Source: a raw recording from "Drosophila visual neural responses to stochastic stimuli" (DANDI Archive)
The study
The authors altered ion channel expression in single cell types of the fly motion-detection circuit and imaged living flies viewing visual stimuli, to ask how the timing of inputs to the direction-selective T4 (light edges) and T5 (dark edges) neurons relates to the speed tuning of motion detection.

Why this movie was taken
It is one of many recordings collected to compare manipulated flies with controls. Going by its label, this female is a genetic control carrying the slo (potassium channel) overexpression transgene with no target cell type. T4 and T5 in the optic lobe express GCaMP6f, which brightens as calcium rises; two-photon imaging, 930 nm excitation. Left: fluorescence at fixed contrast. Right: dF/F against each pixel's 25th percentile in the clip, from -37.6% (black) to +357.3% (white), dim pixels damped. The clip covers 0 to 59.69 s in 195 frames, each averaging 4 raw frames (about 0.31 s, assuming 13 Hz; the series header says 3 Hz, taken as an error). It is the first 780 of 12762 raw frames. Stimuli included isolated bars, but their timing in this clip is not stored. Stripes or uniform flicker are probably stray light. Frames appear already motion-corrected, which can leave black margins and jumps. Scale unknown; orientation may be rotated or mirrored.

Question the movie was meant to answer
How does calcium in T4 and T5 neurons of a control fly behave over time and across the field during visual stimulation?

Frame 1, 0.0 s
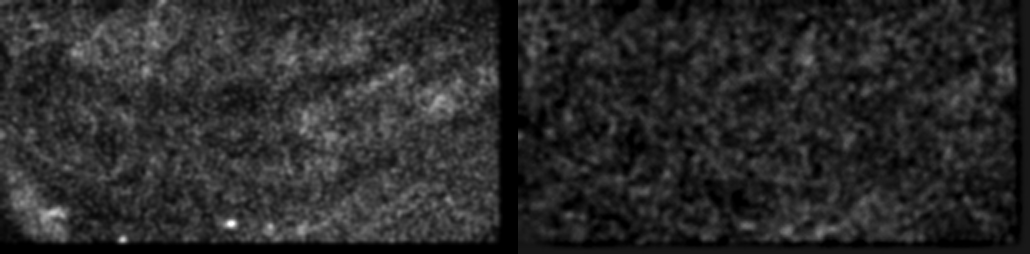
T4 and T5 are the first strongly direction-selective neurons in the fly's motion pathways. From other work, T4 dendrites in the medulla collect inputs carrying light increments and T5 dendrites in the lobula collect those carrying decrements. Each dendrite compares differently timed signals from neighbouring points in visual space, so motion one way depolarises the cell, opens voltage-gated calcium channels and raises GCaMP6f fluorescence. Their axons sort by preferred direction into four lobula plate layers, retinotopically, so a local bar should excite a local patch. Slo, a calcium-activated potassium channel, could speed repolarisation and shift that timing; here the transgene has no target cell type, so the circuit should behave essentially as normal.

At the start, the T4/T5 population is close to resting calcium. The labelled neurites form faint oblique bands and brighter patches in raw fluorescence, probably neuropil layers, though I cannot assign them to lobula plate, lobula or medulla. Those brighter patches have no matching dF/F rise, so they more likely reflect dense processes or more indicator than activity. The dF/F map is low, fine-grained speckle, including in the close-up, where photon noise would hide weak responses; no group of terminals is clearly responding.

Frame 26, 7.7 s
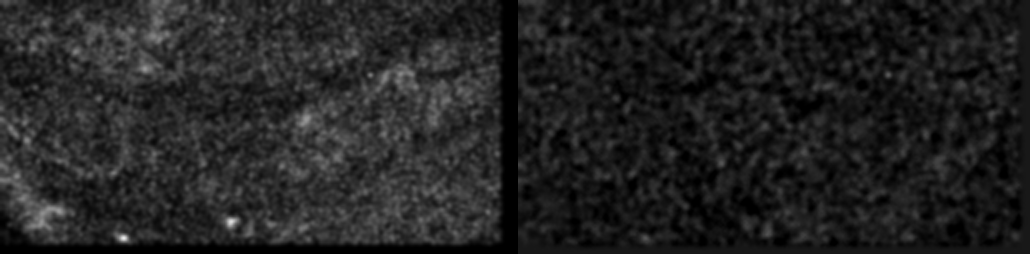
Two separate groups of T4/T5 processes carry a local rise in signal, then return slowly to baseline. At 0.3 s GCaMP6f is briefly brighter at the far end of the oblique band and in a small patch across the dark gap. By 1.2 s that signal has passed to a patch in the far neuropil, still across the gap, and to the far corner, in raw fluorescence as well as dF/F. Both weaken through 2.5 and 3.7 s and are nearly gone by 5.2 s, while the nearer part of the oblique band shows no comparable rise.

A local stimulus exciting processes in two layers or neuropils could produce this, since each holds its own retinotopic map. But GCaMP6-type indicators lose signal at about 1 to 5 per second at 20 °C (PMC5138832), so a fade lasting several seconds would need continuing input or slow calcium clearance. The weaker fall in background across the whole field is probably stray stimulus light as the display darkens, not calcium. From 5.2 to 7.7 s, the population looks quiet.

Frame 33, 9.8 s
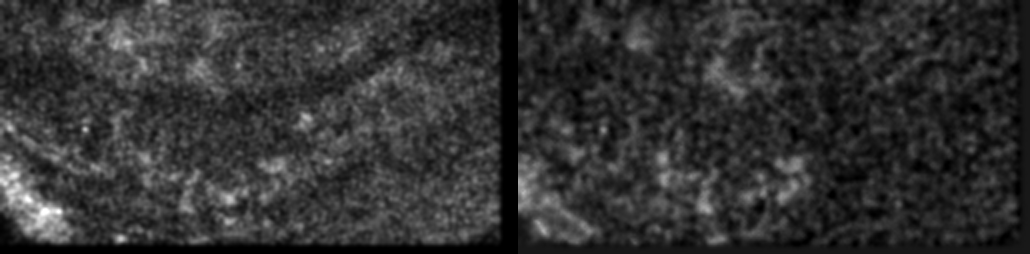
After about a second more of quiet, T4/T5 processes gain calcium at several sites within roughly 0.6 s. Up to 8.6 s the population stays at baseline, and 9.2 s adds only a hint. At 9.5 s short, stubby processes brighten beside the thin curved process, and by 9.8 s separate clumps along the curved band, patches in the neuropil across the dark gap and the densely labelled corner are all up. The far half of the band stays near baseline.

Clumps spaced along a band would fit neighbouring retinotopic columns being driven by a stimulus in one part of the visual field, with calcium entering through voltage-gated channels. A faint, even rise in background also begins at about this time; it is probably stray light from a brightening display, so light-edge T4 input is a plausible drive. The fine curved process and the oblique band keep their resting appearance, so a large focal shift is unlikely. The dense corner brightens in its own resting pattern, as if its labelled cells were gaining calcium too.

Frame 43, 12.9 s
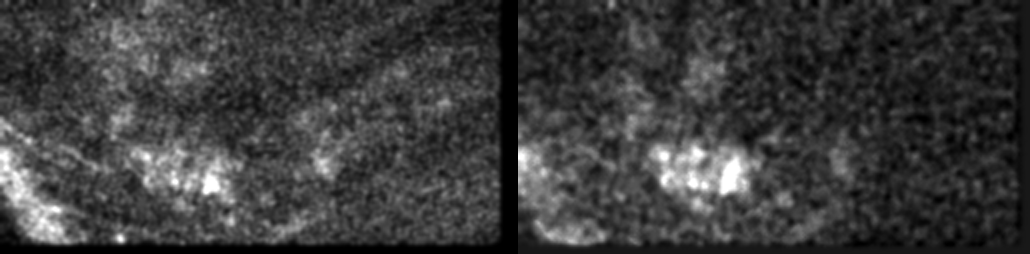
A local wave of T4/T5 calcium now appears to pass through the labelled neuropil, the first convincing travelling response here. The diffuse activity of 9.8 to 10.8 s largely fades by 11.4 s, leaving a small hotspot in the curved band. At 12.0 s a compact group of processes beside the thin curved process brightens sharply; by 12.3 s its signal trails inward, and at 12.6 s the next clumps along the band take over. By 12.9 s the first group is back near baseline, while a larger, clumped group farther along is strongly active and the old hotspot has faded.

The likely cause is a bar or edge crossing the visual field, exciting successive retinotopic columns whose calcium channels open in turn; the clumps may be individual columns' processes. Successive flashes at separate positions could also do this. Each site loses about half its signal in 0.3 to 0.6 s, which fits GCaMP6f and intact repolarisation, expected in this control. The brain shifts sideways far less than the active site moves between frames, so displacement cannot explain the wave.

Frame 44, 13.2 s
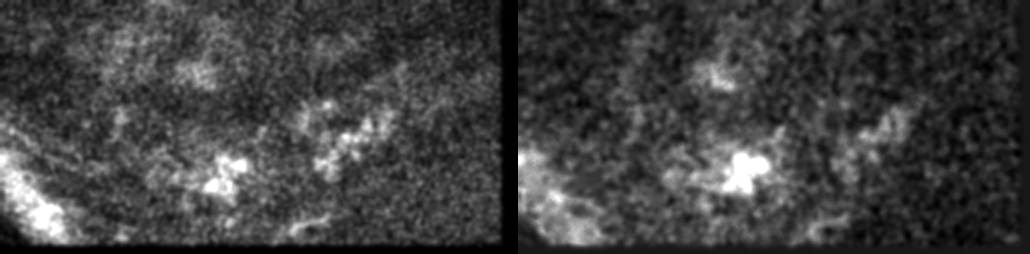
The calcium wave in the T4/T5 processes keeps travelling along the band, away from the densely labelled corner. Within about 0.3 s the trailing clumps of the active group fall most of the way to baseline, while its leading end grows into a compact, multi-lobed cluster with very strong dF/F. That rise at the front and loss behind is what sequential excitation of neighbouring columns would produce, and it strengthens the moving-bar or edge reading, though successive flashes remain possible.

Across the dark gap, a smaller patch sharpens at about the same level along the band, so a second layer or neuropil with its own retinotopic map is probably receiving the same stimulus. Farther ahead, clumps in the oblique band brighten, probably the next columns starting to respond. The dense corner also rises, from about 45% to 100% above the rest of the field since 12.6 s; its cells are probably gaining calcium, since the fine processes nearby keep their resting appearance.

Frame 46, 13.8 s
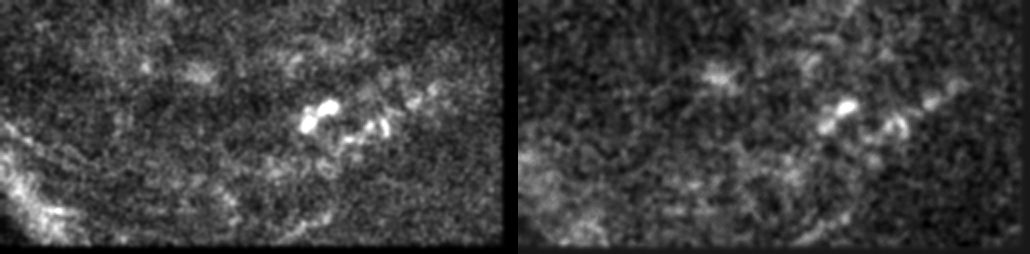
The T4/T5 calcium wave moves on down the oblique band, and the columns it leaves behind recover quickly. The multi-lobed cluster collapses within about 0.3 s to weak, scattered clumps and is close to baseline by 13.8 s. Meanwhile a pair of compact clumps farther along brightens at 13.5 s and stays bright, and by 13.8 s small spots appear toward the band's far end. Activation and recovery in this order fit a bar or edge exciting successive columns. The fast fall is near GCaMP6f's own decay, so calcium entry probably stopped abruptly.

The new pair is very bright in raw fluorescence but only moderate in dF/F, so those processes probably have a higher baseline signal. Across the gap, the patch stays in place and fades slightly instead of following the wave, which weakens my suggestion that it shares the same stimulus. The dense corner loses about half its dF/F rise since 13.2 s, so its cells, too, are probably losing calcium.

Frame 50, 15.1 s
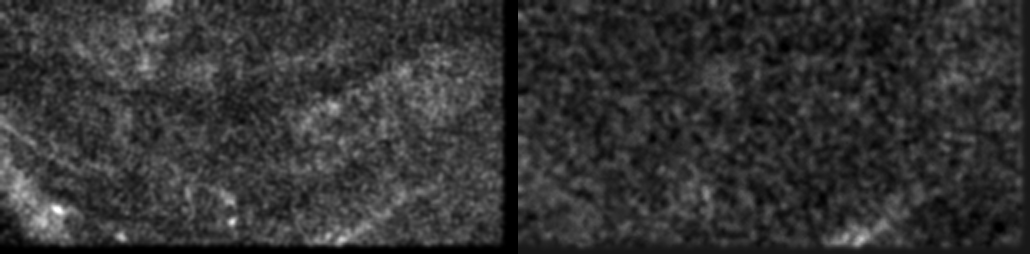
The T4/T5 calcium wave reaches the far end of the oblique band and then dies out, returning the population to near baseline. At 14.2 s the pair of clumps is still active, though its trailing member has weakened, and a string of small spots brightens most at its far end, as expected if the last columns in view are being recruited. By 14.5 s the pair and string have both dropped sharply, and little remains by 14.8 s. Their shared fall suggests that excitatory drive ended, perhaps because the stimulus stopped or left the mapped region, with calcium then clearing at a rate compatible with GCaMP6f.

The pair's site stays faintly visible in raw fluorescence after its dF/F is gone, supporting a higher resting signal there. Across the gap, the patch fades more slowly. At 15.1 s a process at the tissue edge brightens alone; it was also visible at 13.8 s, so it may be a new local response or tissue moving back into focus.

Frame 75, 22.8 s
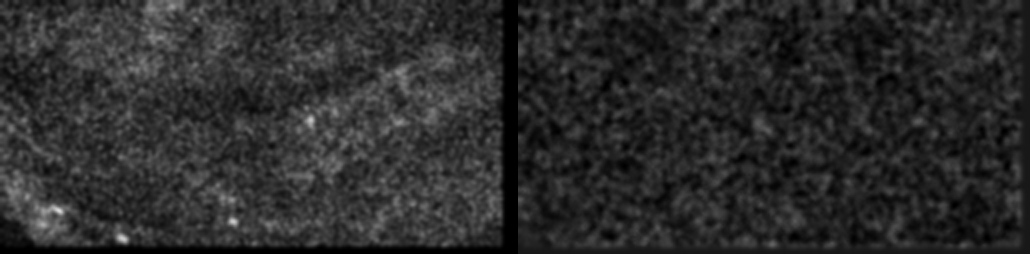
The T4/T5 population gives one last local response at the tissue edge, then settles to resting calcium, and no new wave follows. The process at the edge keeps brightening after 15.1 s, peaks at 15.4 s as a pair of parallel lines about 100% above the rest of the field, falls by nearly half by 16.0 s and is faint by 16.9 s; a remnant flickers until about 17.8 s. Its fall over roughly half a second is close to GCaMP6f's own decay, so this was probably a brief calcium response in a bundle of neurites.

The oblique band stays visible in raw fluorescence with flat dF/F, so its outline reflects resting indicator rather than activity. Across the gap, the patch that faded earlier rises again by itself from 17.8 s, peaks near 18.5 s at about 50%, and lingers weakly until 21.5 s. With the band silent, this suggests a weak, independent local input, since GCaMP6f decay alone would be quicker. The background stays raised until about 22 s, probably stray light from a bright display, so silence here may mean steady light without motion.

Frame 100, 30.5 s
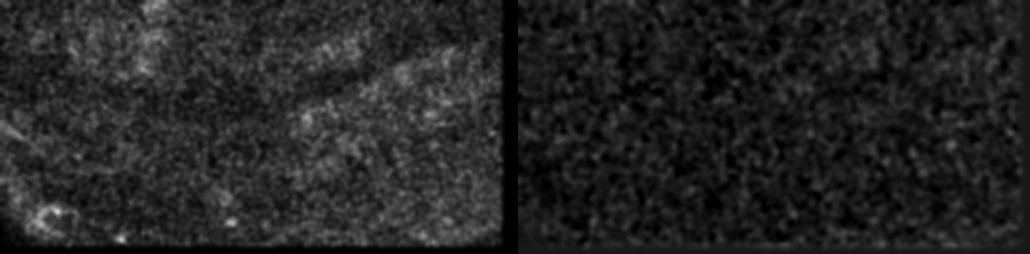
The T4/T5 population leaves its quiet state for a second strong sequence of local calcium responses, then returns to rest. At 24.0 s one clump at the tissue edge, across the gap from the dense corner, brightens alone. At 24.3 s a faint string of processes runs inward from it, and by 24.6 s a compact spot lights at the start of the curved band. By 25.2 s a multi-lobed cluster farther along is strongly active, with a weaker patch across the gap. At 26.5 s the cluster has largely decayed, while an arc of processes in the oblique band, the neuropil beyond it and the far corner are raised. Only faint traces remain at 28.0 s.

This wave follows the same stretch of band in the same direction as the one from 12.0 to 13.2 s, about 12.3 s later, so an edge has probably crossed the same columns again. The background, which rose through the first bout, falls through this one. If that is stray display light, the first edge was probably light and this one dark, which would favour T4 then and T5 now; the labelling cannot confirm this. The dense corner stays put and hardly brightens. The far neuropil and far corner also rose together at 1.2 s, again while the background fell.

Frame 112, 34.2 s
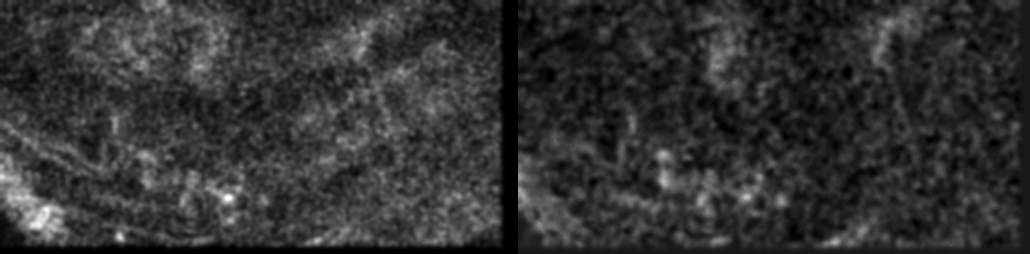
The T4/T5 population rests for about three more seconds, then gains GCaMP6f signal at many separated sites within roughly 0.6 s. Until 33.5 s dF/F stays near baseline, apart from a faint, persistent patch in the far neuropil. At 33.8 s that patch and the process at the tissue edge brighten first. By 34.2 s a row of clumps in the curved band, a short upright process beside it, patches across the dark gap and the far neuropil, and the dense corner are all brighter.

This resembles 9.8 s more than the orderly waves. Such near-simultaneous recruitment suggests a broad stimulus or several edges driving many columns at once, rather than one bar crossing them in turn. The background begins to climb here as it did then, so the display is probably brightening again. The discrete clumps fit calcium entering particular columns' processes. The oblique band and fine curved process keep their resting appearance, so a large focal shift is unlikely, and the dense corner brightens in its resting pattern. Whether a wave follows, as it did then, should show how far the two bouts share a stimulus.

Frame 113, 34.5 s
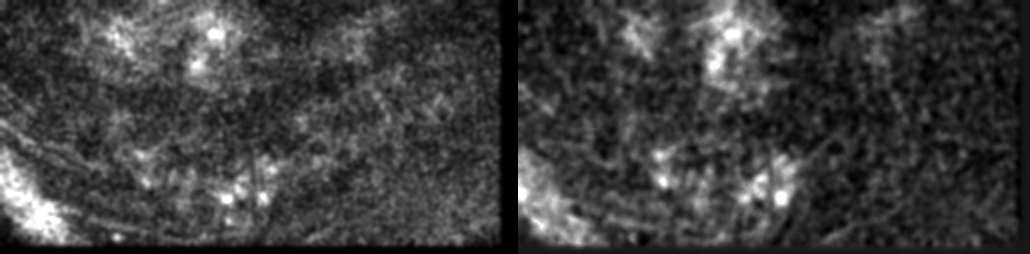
Calcium activity in the T4/T5 population is concentrating into two strongly active groups facing each other across the dark gap. Within about 0.3 s, the diffuse rise beyond the gap sharpens into two very bright clumps with weaker surrounding processes, plus a fainter neighbouring patch. In the curved band, clumps at the end away from the dense corner strengthen, while a clump nearer the corner stays active. The far neuropil dims meanwhile, so stray light across the whole field cannot explain this.

Strong simultaneous drive to two layers or neuropils, each with its own retinotopic map, is the likeliest cause, with calcium channels opening in locally excited columns; the rise is fast enough for GCaMP6f. This revives the shared-stimulus idea I weakened at 13.8 s, although coincidence remains possible. No travelling wave is clear yet. The dense corner jumps from about 30% to 90% above the rest of the field; its cells probably gain calcium along with the neuropil, because resting structures elsewhere show no matching loss of focus.

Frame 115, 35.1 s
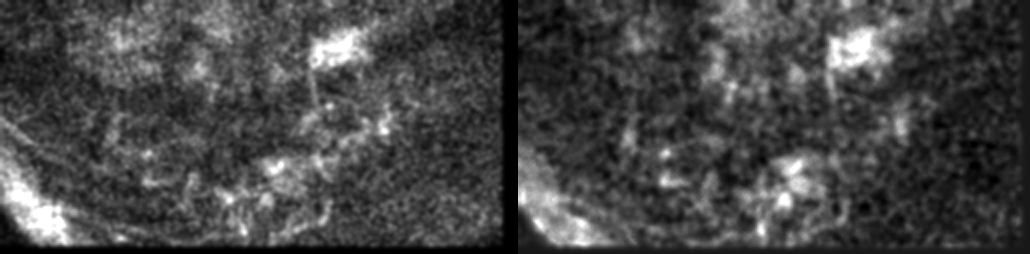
Activity beyond the dark gap passes from one group of T4/T5 processes to another, giving the travelling response that was missing at 34.5 s. By 34.8 s the two very bright clumps have spread into a broken ring, while a compact, sharp-edged patch farther from the dense corner lights up. By 35.1 s the ring has mostly decayed and this patch is strongly active, along with a thin process running from it into the gap. That process is probably a neurite of a responding cell, but I cannot trace it to the band.

In the curved band the main cluster strengthens at 34.8 s and is still active at 35.1 s, when weaker spots appear toward the far end. Activity on both sides thus extends away from the corner, as expected if one moving edge drives two retinotopic maps, though successive flashes could do the same. The brain shifts slightly sideways in these frames, which may alter the weaker changes but hardly this local handover.

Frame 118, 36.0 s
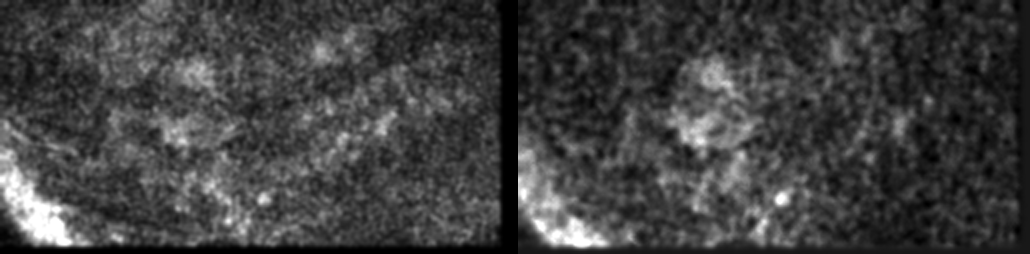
Beyond the dark gap, calcium leaves one set of T4/T5 processes and appears in others back toward the dense corner. The sharp-edged patch and its thin process drop sharply by 35.4 s and are nearly gone by 36.0 s, a decline compatible with calcium entry stopping and GCaMP6f decaying. Intermediate clumps are active at 35.4 s, a bright one bordering the gap at 35.7 s, and a broken ring still nearer the corner at 36.0 s.

This runs opposite to the previous handover, so a single edge moving steadily away from the corner no longer explains it. Reversed motion, a second edge or separate flashes are possible; the stimulus record is missing.

In the curved band, the main cluster fades while one compact spot, active since 34.5 s, outlasts it. This spot lies where the hotspot lingered at 11.4 s, so the same varicosity or end-on neurite probably receives sustained input each time. The far-end spots rise only slightly, then weaken. The dense corner climbs to a second peak at 36.0 s, much as it peaked twice in the first bout, which suggests repeated drive to its cells.

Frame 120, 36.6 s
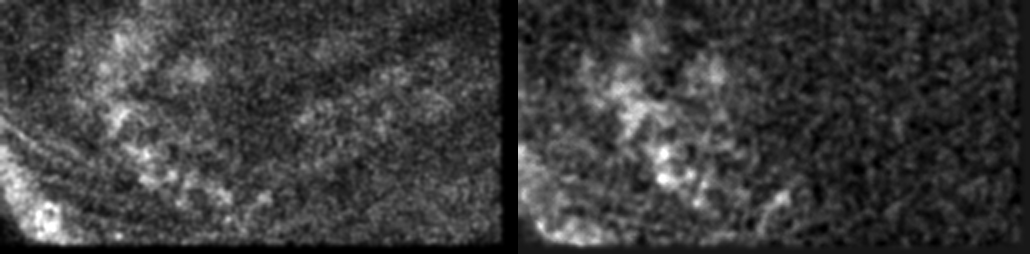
Calcium in the T4/T5 population keeps shifting toward the dense corner, and a layer-like row of processes facing that corner is now active. The near side of the broken ring loses most of its signal by 36.3 s as separate clumps closer to the corner brighten. By 36.6 s these have joined a curved chain of clumps, strong in raw fluorescence and dF/F, while the far oblique band is quiet.

The chain's near-simultaneous activation suggests that an extended edge is exciting many neighbouring columns, or that processes in another layer are being driven. The ring's other patch stays in place and only weakens, so sideways displacement cannot explain the handover. The compact spot also fades, perhaps as its input ends.

The dense corner dims enough to show again the ring around a dark centre that is visible there at rest, probably a cell body whose nucleus excludes GCaMP6f. T4 and T5 cell bodies lie in the cortex behind the lobula plate (PMC6338461), so the corner may be part of that cortex, with its rise reporting calcium in cell bodies.

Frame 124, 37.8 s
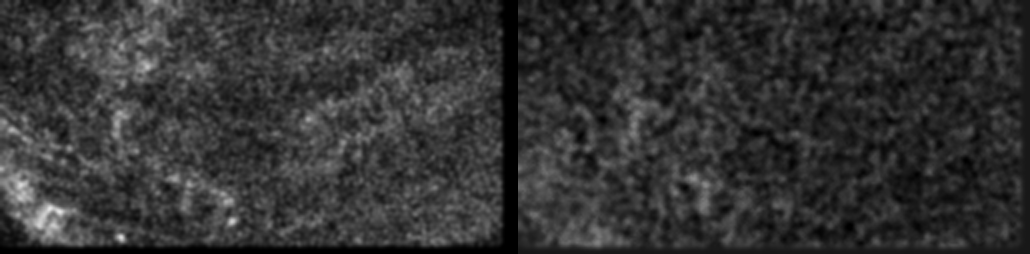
The T4/T5 processes in the chain facing the dense corner lose their calcium within about a second, ending this third and longest bout of activity. The strongly active area falls by about 40% at 36.9 s, by three quarters at 37.2 s and almost completely by 37.8 s. The limb of the chain in the curved band drops fastest, while the limb beside the upright process fades more slowly. No new group takes over, unlike the earlier handovers, so excitatory drive probably ended across all these columns, letting calcium channels close and GCaMP6f decay. The slow tail may be residual calcium or weak continuing input.

Small spots along the chain and the far oblique band stay visible in raw fluorescence with little dF/F, so they mostly show resting indicator. The dense corner declines more slowly, halving over about a second, as expected if bulky cell bodies clear calcium later than fine processes. This bout began about 10 s after the second, so its onset does not keep the 12 s spacing of the first two waves.

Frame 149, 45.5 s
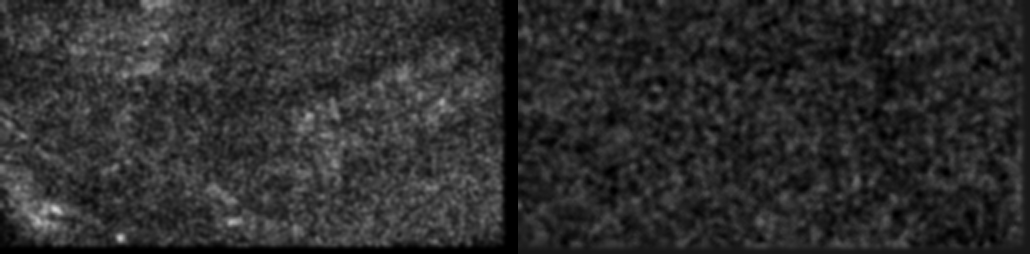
The T4/T5 population finishes clearing its calcium and then stays at rest for the longest stretch since the gap between the first two waves. At 39.1 s weak dF/F remains near the former chain and in one small, diffuse patch beyond it. All of this is gone by 40.3 s, and no group of processes responds through 45.5 s. The last remnants are slower than GCaMP6f decay alone would predict, so weak residual input or slow calcium clearance probably held them up. The later silence suggests that no effective stimulus reached these columns, or that it moved in directions they do not prefer.

The oblique band and dense corner stay visible in raw fluorescence, again reporting resting indicator. The fine edge processes fade and partly return with almost no dF/F change, so small focal drift alone produces little signal here. That supports calcium as the source of the strong earlier responses, although larger shifts could have contributed then.

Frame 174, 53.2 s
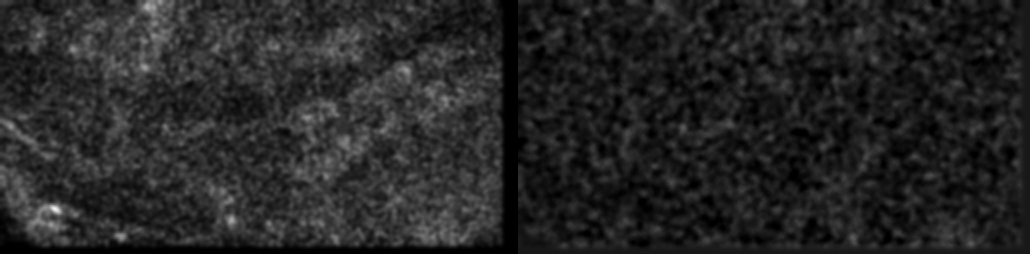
The T4/T5 population breaks its silence with a fourth bout, smaller in extent but with a clear travelling wave, and is back at resting calcium by 53.2 s. Activity begins in the far neuropil at 47.4 s; by 48.0 s a second cluster beyond the dark gap, a clump in the oblique band and the diffuse far corner are also up. Strong dF/F then passes to a patch bordering the gap at 48.3 s, to its neighbours toward the dense corner's side at 48.6 and 48.9 s, and to a compact clump at the tissue edge at 49.2 s, each site fading within about 0.3 to 0.6 s. The edge clump is gone by 50.8 s.

This path and direction match the return wave of 35.7 to 36.6 s, about 12.3 s earlier, just as the second bout retraced the first. The background again falls during the later wave, so a dark edge following a light edge along the same course is a likely cause, with T5 probably contributing more here. Separate flashes remain possible. The dense corner stays near baseline. The far neuropil and far corner rise together as at 1.2 and 26.5 s, and both linger until about 52 s, probably from residual input or slow clearance.

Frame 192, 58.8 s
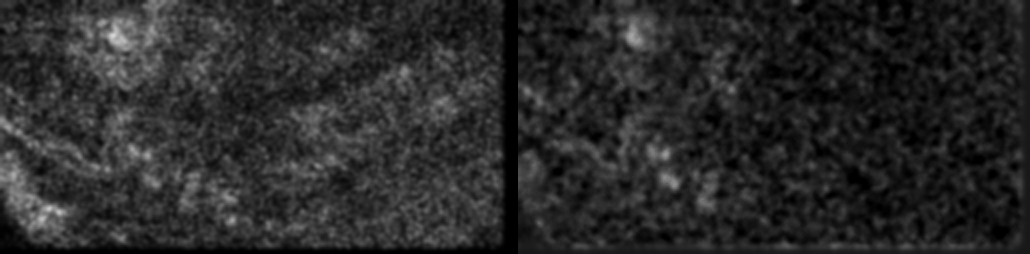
The T4/T5 population rests for over four more seconds, then gains GCaMP6f signal at several separated sites within about a second. Until 57.8 s dF/F stays at noise level, and the oblique band is visible only through resting indicator. By 58.8 s a compact patch across the dark gap and a row of clumps in the curved band are active, while the far oblique band stays silent.

This closely matches the onsets near 9.5 and 34.2 s, each about 24.5 s apart. A stimulus sequence repeating at that period, driving many of the same columns each time, is the likeliest cause, so the pattern is more regular than I allowed at 37.8 s. The background starts to climb again too, probably because the display brightens.

The fine curved process rises slightly in dF/F but keeps its resting double outline, so a large focal shift is unlikely. The dense corner begins to brighten, as at each earlier onset of this kind, which suggests that its cells are driven in the same phase of the sequence.

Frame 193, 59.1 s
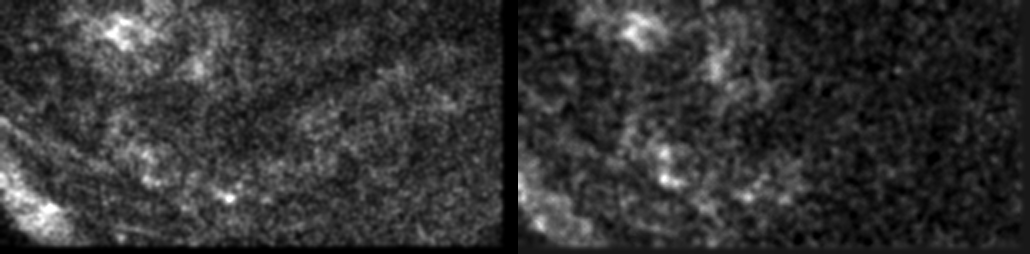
Calcium is rising and spreading through the T4/T5 population on both sides of the dark gap. Within about 0.3 s, the patch beyond the gap grows into a larger, lobed cluster, and a second elongated group appears beside it, farther from the dense corner. In the curved band, the main clump stays active, a neighbouring one weakens, and smaller spots rise farther along. The far oblique band stays at baseline, so stray light over the whole field cannot explain this.

Active groups facing each other across the gap, with a fainter neighbour, resemble 34.5 s, about 24.6 s earlier. That strengthens the case for a repeating stimulus driving the same columns in two retinotopic maps, although no travelling wave is clear yet.

The dense corner climbs from under 20% to about 65% above the rest of the field, in the same pattern it shows at rest. Calcium rising in its cell bodies is likelier than a focal shift, because the oblique band stays as sharp as before.

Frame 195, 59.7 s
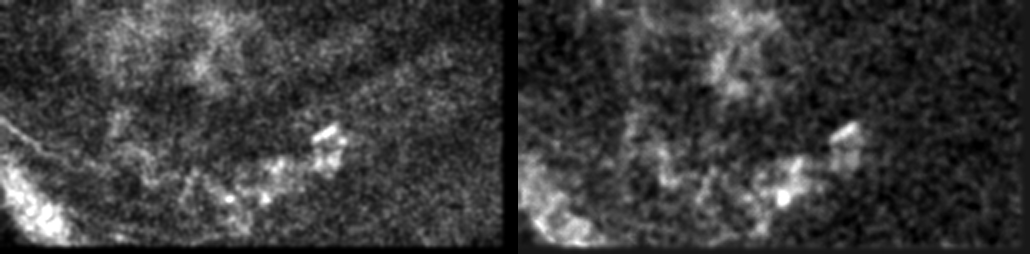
Calcium in the T4/T5 population now travels away from the dense corner on both sides of the dark gap, supplying the wave that was missing at 59.1 s. In the curved band, clumps midway along strengthen by 59.4 s as those nearer the corner weaken, and a separate patch farther on appears as a faint ring. By 59.7 s that patch is strongly active, with one sharp, elongated process, probably a neurite or terminal filled with calcium. Beyond the gap, the lobed cluster fades while its neighbour expands into a broken ring.

A moving edge exciting successive columns in two retinotopic maps fits best, with calcium channels closing behind it, though successive flashes could also do this. The shared direction resembles 35.1 s, about 24.6 s earlier, supporting a repeating stimulus, but the strong new patch is now in the band, so the repeat is not exact. The dense corner is still rising, to about twice its resting signal. The clip ends before recovery.

